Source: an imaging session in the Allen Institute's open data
# Strong contrast quiets most inhibitory neurons in the upper layers of one mouse's visual cortex

A stronger visual stimulus might be expected to recruit more inhibitory neurons. In the top 300 µm of this mouse's primary visual cortex, most did the opposite. Of 584 inhibitory cells, 78% became less active as the contrast of a drifting grating rose, and only 16% became more active. The majority was busiest when the screen showed faint stripes or nothing at all.

The two groups looked like the ends of a see-saw, as if the small one were silencing the large one. Fast gratings broke that pattern: they drove the minority only weakly, yet suppressed the majority just as deeply. Running lifted both groups together.

## The circuit and the experiment

Cortical inhibitory neurons come in a few families. Parvalbumin (PV) cells inhibit the cell bodies of excitatory neurons, and somatostatin (SST) cells inhibit their dendrites. Cells containing vasoactive intestinal peptide (VIP) mainly inhibit SST cells, which inhibit them in return. Layer 1, at the surface, holds further types, including neurogliaform cells that produce slow, widespread inhibition. In earlier work, VIP cells responded to faint gratings and were suppressed by strong ones, while SST cells needed high contrast (Millman and colleagues, eLife, 2020).

This five-month-old female mouse carried the calcium indicator jGCaMP8s in inhibitory neurons of all families. The recording does not say which cell belongs to which, so every family name attached to a result below is a guess. Eight planes, each 400 µm wide and 32 to 298 µm deep, were imaged 9.5 times a second. They run from layer 1 to about the bottom of layer 2/3.

The mouse was head-fixed on a disc and free to run, with no task. It saw 1,095 gratings drifting in eight directions, each for 2 s with 1 s of grey between, plus 25 blank trials. Two 14-minute blocks varied contrast from 5 to 80% at a drift rate of 1 Hz. Two others varied drift rate from 1 to 15 Hz at 80% contrast. Six minutes of grey divided the hour. The stimulus log ran 20 s early and only numbered the gratings, so their timing and identity were inferred with the help of the cells' responses.

Activity is given as the percentage rise in fluorescence above a cell's baseline (ΔF/F), called "points" here to keep it apart from percent contrast.

## Three cells in four fall as contrast rises

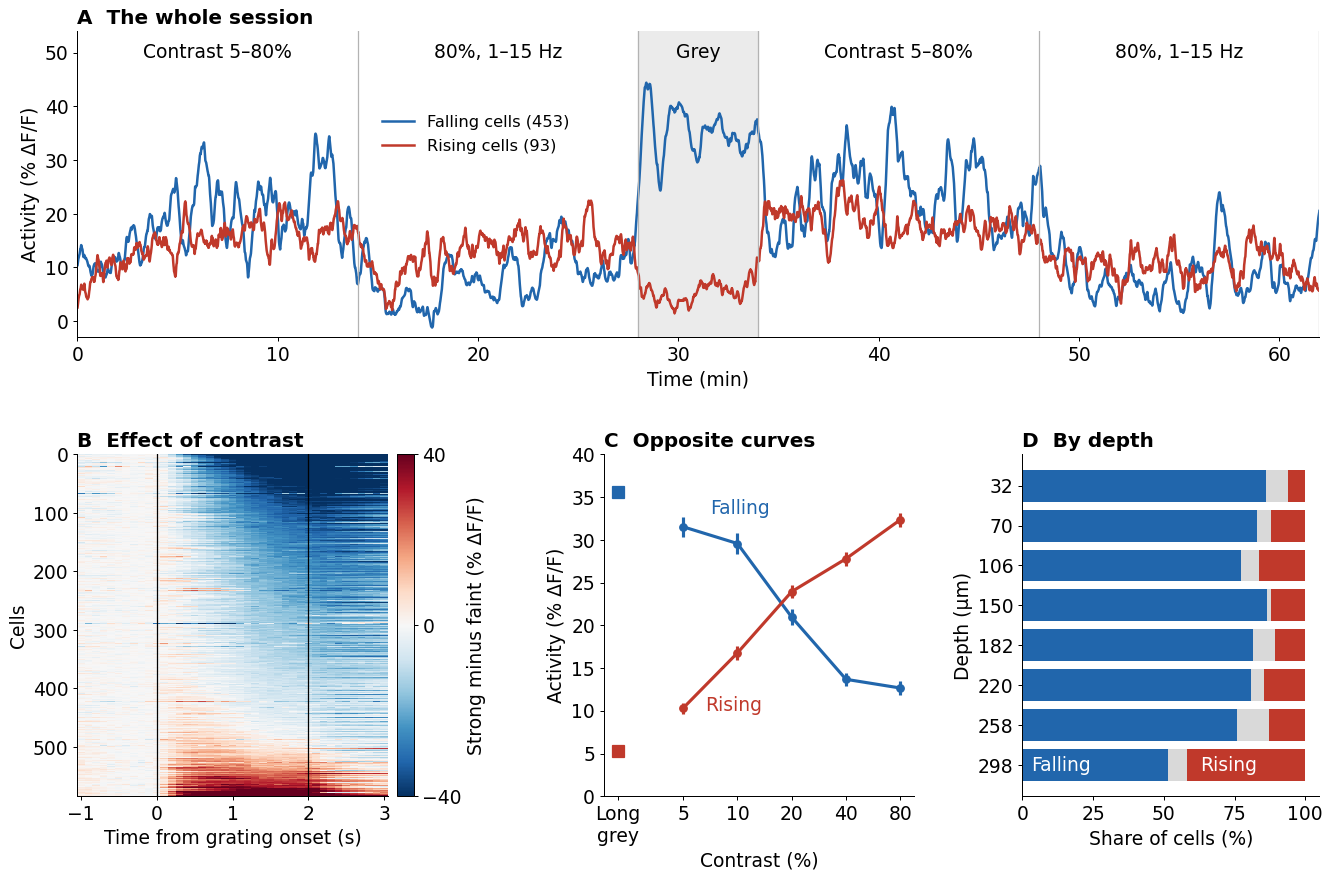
In the second half of a grating, 453 cells were reliably less active at higher contrast and 93 were more active. I call them falling and rising cells. From 5% to 80% contrast, falling cells dropped from 32 to 13 points, mostly between 10% and 40%. Rising cells climbed from 10 to 32 points. The average over all cells fell from 27 to 16. The groups are the two sides of a continuous spread, but a cell's side was stable: 94% of cells leaned the same way in both contrast blocks, which began 34 minutes apart.

The fall was more than a smaller response. From the same starting activity, an 80% grating left 303 cells, 52% of the total, lower than a blank trial did, and about a quarter of cells higher. The whole population averaged 30 points during the long grey period and 9 points in each of the all-high-contrast blocks, one before it and one after. Slow fading of the signal cannot produce that order.

Such a large majority invites suspicion. Running did not create it, since 459 cells fell on trials when the mouse ran throughout. Nor did the correction for neuropil, the glow of surrounding axons and dendrites, since 487 cells fell without it.

The harder rival is blood. Gratings are known to dim even activity-independent fluorescence, through changes in the vessels (Yogesh and colleagues, eLife, 2025). Here the neuropil did dim with contrast, by 6% at the surface, 21% at 182 µm and 9% at the bottom. But the rapid fluctuations of a typical falling cell lost 58% of their variance above noise, more than such dimming would explain. If all the neuropil dimming is nevertheless treated as shadow, 47% of cells still fall and 25 to 30% rise. The suppression is therefore very likely real, though in that worst case it reaches just under half the cells.

One likely mechanism is that strong, large gratings recruit SST cells, which inhibit other interneurons. Falling cells may also follow their input, since layer 2/3 excitatory cells in Millman's study responded more to faint gratings than to strong ones. The surprise is the effect's reach. VIP cells are a minority of cortical interneurons, so other families probably fall as well.

## The balance shifts abruptly at the bottom

Falling cells made up 76 to 86% of every plane from 32 to 258 µm. That includes 86% of the topmost plane, in layer 1, where VIP cells are uncommon. Rising cells made up 6% of that plane and 11 to 16% of the next six. At 298 µm they jumped to 42%, or 30 of 72 cells, and the jump held among the brighter half of the cells.

The deepest plane probably borders layer 4, where thalamic input is strongest and PV and SST cells dominate. It is only one plane, however, and the layers were not confirmed anatomically.

Falling cells also differed among themselves. Faint gratings of 5 or 10% drove 184 of them above their blank-trial level, and already suppressed 46. Those driven by faint gratings were commonest at 150 to 220 µm, where they made up 58% of falling cells, against 29% above and 34% below. They resemble the published VIP cells. Most of the others simply gave up ongoing activity when a strong pattern appeared.

## The minority's signal changes faster

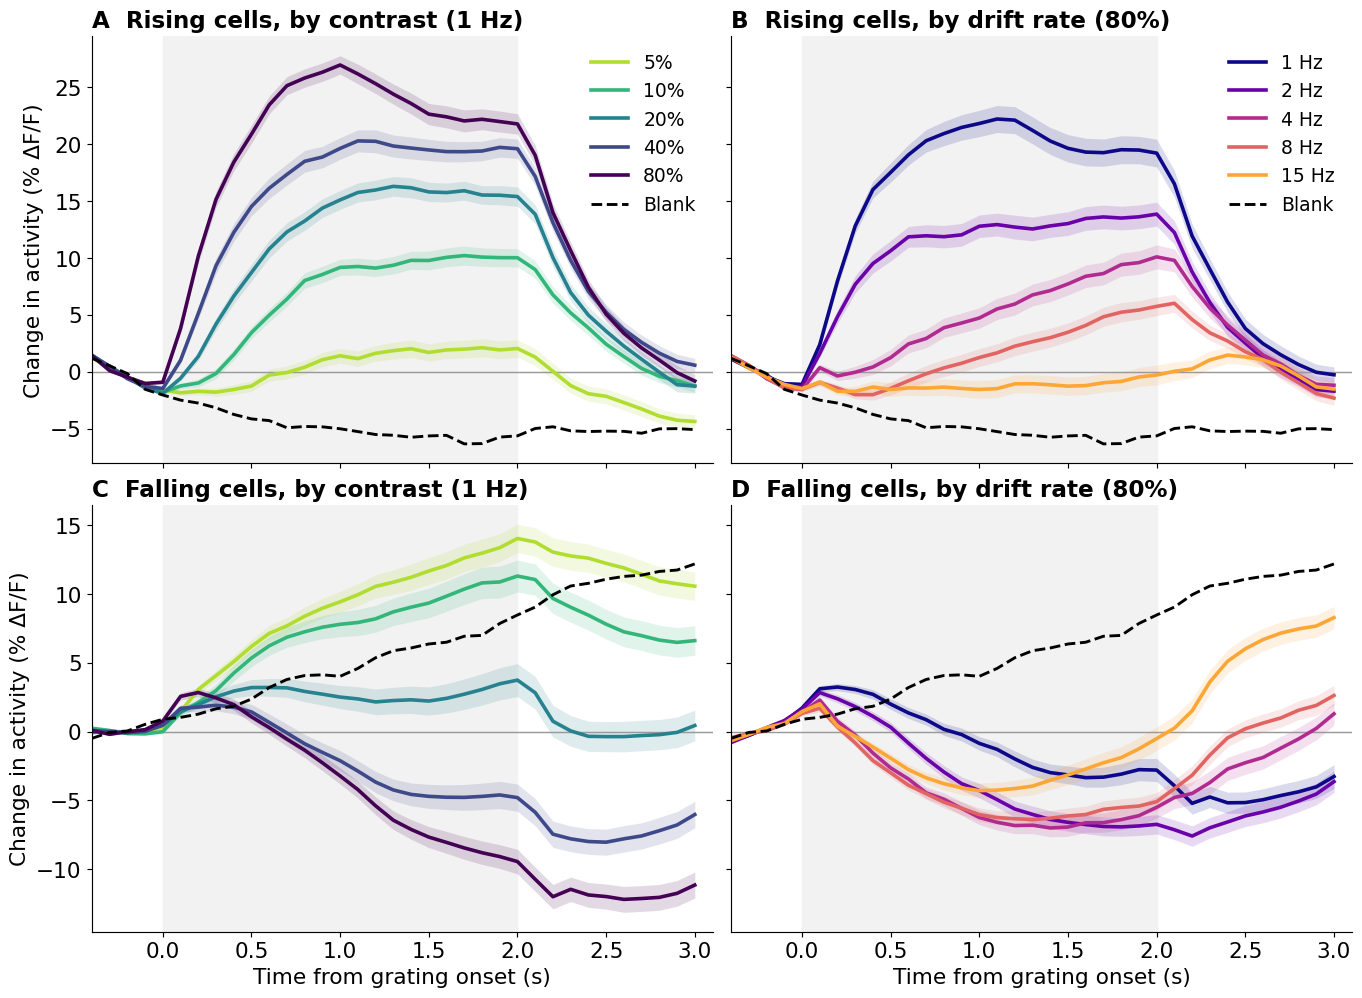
For the first third of a second, contrast increased the population's fluorescence. At 0.1 s, 122 cells were brighter for stronger gratings and only 8 were dimmer. Falling cells took the numerical lead at 0.4 s, and the population average changed sign by 0.5 s. At 2 s the count was 79 up and 452 down. Part of the early rise may belong to the neuropil, since a harsher correction halved the count of 122.

The typical rising cell reached half of its contrast effect in 0.23 s. The typical falling cell took 0.93 s, and the group was still diverging when the grating ended. Its timing showed no trend with depth, so nothing suggests a wave of suppression travelling through the layers.

This order fits rising cells inhibiting falling cells, but it is weak evidence. Calcium accumulates and clears slowly, and the falling cells' signals were sluggish even on a grey screen, with a time constant of about 2 s. If that sluggishness is due to calcium, their firing reached half its contrast effect within about 0.2 s, only about one imaging frame behind the rising cells.

## Fast gratings break the see-saw

If the rising cells as a group caused the suppression, a stimulus that failed to drive them should fail to suppress. Fast drift provides the test, because 75 of the 93 rising cells preferred the slowest rate.

Compared with blank trials at matched running speed and starting activity, rising cells gained 22 points at 1 Hz. At 15 Hz they gained only about 3, or 5 without matching speed. Falling cells lost 11 points at both rates, and 14 to 15 points at the rates between (panels B and D above). Fast gratings also seemed to act sooner. Between 0.3 and 0.8 s, falling cells were down 6 points at 15 Hz and 2 points at 1 Hz, although a harsher neuropil correction closed most of that gap.

The groups also showed little sign of opposing each other from moment to moment. With stimulus, running and slow drift accounted for, the correlation of their average activities lay between −0.2 and +0.2, depending on the neuropil correction.

The rising cells' overall activity is therefore unlikely to explain the suppression during fast motion. One candidate is a small set of specialists. Fifty-five cells did respond at 15 Hz, about half of them rising cells. Twenty-seven lay in the two deepest planes, so more may lie below the imaged volume. Another candidate is that fast gratings withdraw excitation from the upper layers, leaving interneurons with less drive. Excitatory cells were not recorded, so both remain guesses.

## Suppression outlasts a slow grating

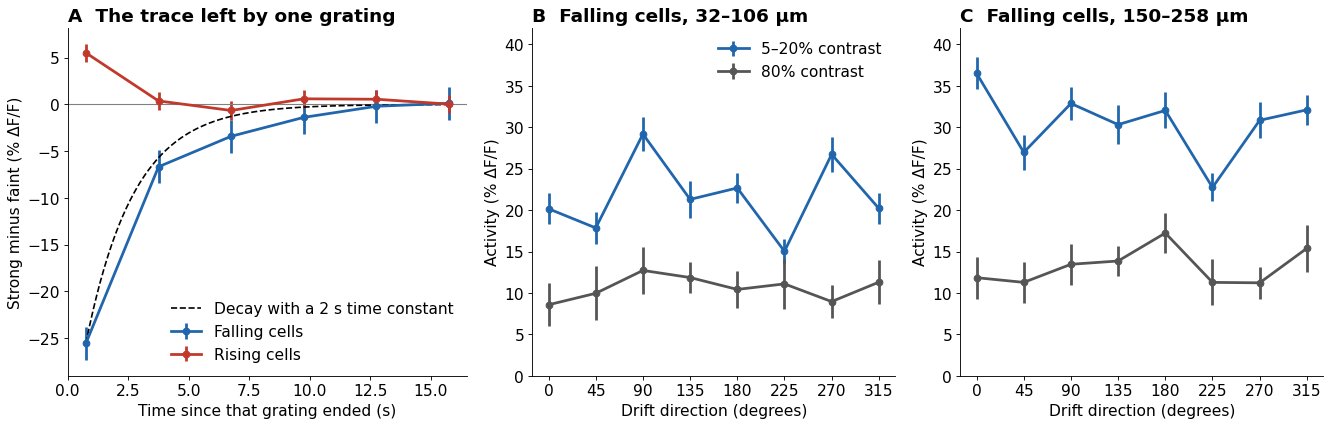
Slow and fast gratings also ended differently. In the second after a 15 Hz grating, falling cells recovered by 9 points. After a 1 Hz grating they did not recover at all, slipping by about 1 point. The difference appeared in both drift-rate blocks, and was the same when the mouse ran without pause. Slow inhibition through GABA-B receptors could hold the cells down, as could adaptation of their excitatory input, and lingering vascular dimming may contribute.

In fluorescence, the effect of a 1 Hz grating outlasted the next two gratings (panel A; bars are 95% confidence intervals). Just under 1 s after a strong grating, falling cells were about 26 points lower than after a faint one. The gap was 7 points at 4 s and 3 points at 7 s, when 129 cells still showed it individually. By 10 s it was no longer reliable. Rising cells, as a group, had lost their trace by 4 s. The share that survived from one trial to the next was about 30% in the top four planes and 10% in the deepest.

This long tail need not be a memory held in firing. Most of it is what the cells' 2 s time constant predicts (dashed line). Even under the most suppressive gratings, a highly active falling cell took about 1 s to lose half its extra signal, and the slowest cells kept the longest traces. Firing estimated from the calcium signal still showed the gap in the first second, but not at 4 s. Slow calcium clearance could thus explain most of the tail.

## Faint gratings reveal a shared preference for horizontal and vertical

At 5 to 20% contrast, 308 falling cells were more active for horizontal and vertical gratings than for oblique ones. Only 8 showed the reverse. In the top three planes the averages were 25 against 19 points, with the peak for horizontal stripes moving vertically (90 and 270 degrees in panel B; bars are standard errors). The bias repeated in both contrast blocks and was not accompanied by a difference in running. At 80% contrast it all but vanished. So uniform a preference may come from pooling many inputs that share a slight bias, until suppression flattens it.

Published VIP cells strongly prefer faint front-to-back motion (0 degrees), the direction in which the world moves during running. Falling cells as a group responded almost equally to that direction and its opposite, at 30 and 28 points, but this hid a difference with depth. At 150 to 258 µm (panel C), 43 favoured front-to-back and 1 the reverse, or 28 and 12 under a harsher neuropil correction. In the top three planes the counts were 3 and 17. The preference was clearest in the rising cells, of which 36 favoured front-to-back and 2 the reverse. Falling cells may thus include the published VIP population, but are not simply that population. All direction names here assume the usual assignment, which the records do not state.

## Strong gratings speed the mouse up, and running lifts both groups

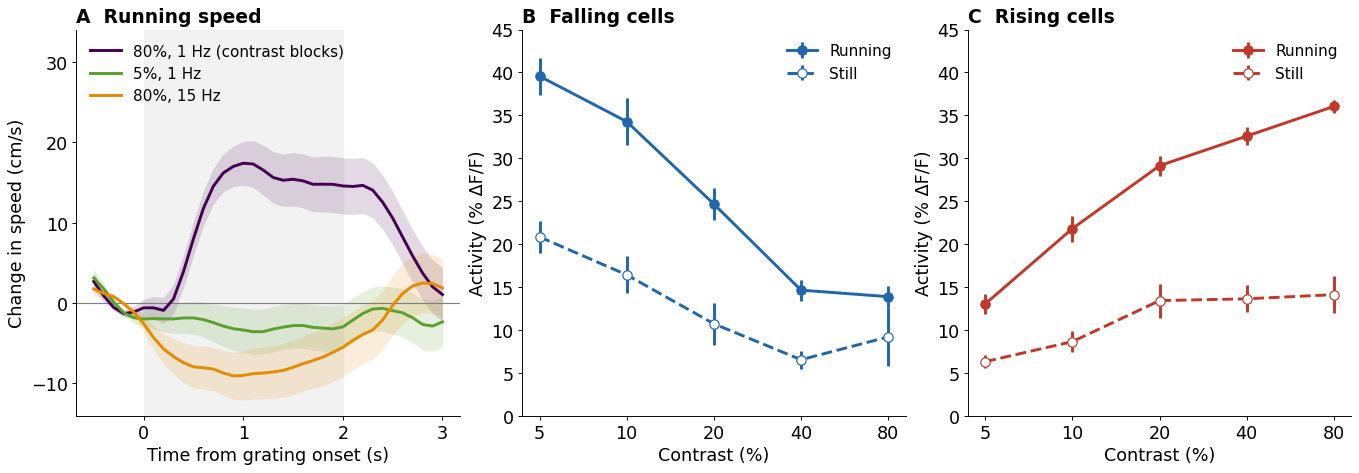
This mouse ran 69% of the time, in bursts that typically lasted 3 s, at a median of 52 cm/s. Although nothing was asked of it, its speed followed the screen. It averaged 26 cm/s during 5% gratings and 44 cm/s during 80% gratings, having entered both at 29 cm/s. The difference emerged 0.4 s after onset, later than the first cortical responses, and appeared in both contrast blocks.

The urge was not constant. The 80%, 1 Hz grating added 10, 10 and 19 cm/s in the first three blocks, but in the last the mouse slowed by 6 cm/s during it. The mouse slowed by 8 cm/s during 15 Hz gratings, but it slowed on blank trials in those blocks too, so fast drift may simply fail to spur it.

Once the stimulus was accounted for, 84% of cells were more active during running and 4% were less active. Running roughly doubled activity in both groups, compared with the few trials on which the mouse paused. It raised falling cells from 19 to 37 points for faint gratings, and rising cells from 14 to 34 points for strong ones. The link was weakest at the surface, with a median correlation of 0.11, and strongest at 258 µm, at 0.35.

Strong contrast therefore suppressed the majority despite encouraging a behaviour that goes with higher activity. Vision had the larger effect: on held-out trials the stimulus predicted 26% of a typical cell's variance, and running 6%.

A simple scheme in which running excites VIP cells and so silences SST cells predicts many cells suppressed by running, and few were. A common rise in gain, perhaps through acetylcholine or stronger excitatory input, fits better. Other work has likewise found VIP, SST and PV cells all enhanced by running during visual stimulation (Pakan and colleagues, eLife, 2016). Pupil size and brain motion were not available, so running cannot be separated from arousal or small movement artefacts.

## The groups are intermingled, and few cells stay out

Neighbours were no more alike in their contrast and drift-rate preferences than distant cells. At similar depths, tuning curves correlated at 0.54 for cells within 50 µm of each other and 0.55 for cells more than 200 µm apart.

Fluctuations unexplained by stimulus or running were slightly more local. Their correlation fell from 0.17 to 0.15 over the same distances, and to 0.12 for cells stacked at least 150 µm apart in depth. Group membership mattered more than position: the correlation was 0.18 between falling cells, 0.11 between rising cells and 0.04 across the groups. This suggests interleaved networks, each with its own shared input spanning the whole field.

Only 1 to 4% of cells, depending on the neuropil correction, were essentially indifferent to the screen, in that the stimulus predicted less than 1% of their variance. They may have had too little signal, or followed inputs that this experiment did not probe.

## What this session adds

In this one mouse, rising contrast changed which inhibitory cells were active. A large population, found at every depth and busy on a grey screen, gave way within a second to a small one that was commonest in the deepest plane. Opposite contrast preferences among interneurons were already known. Particular to this recording are the size of the suppressed majority, its delayed recovery from slow gratings, and its suppression by fast gratings that only weakly engage its apparent opponents.

Fewer active interneurons need not mean less inhibition of excitatory cells, because many of the quieted cells may themselves inhibit interneurons. Calcium signals may also under-report fast-firing PV cells. Identifying these cells by their genes, and recording below 300 µm during fast motion, would test the explanations offered here.

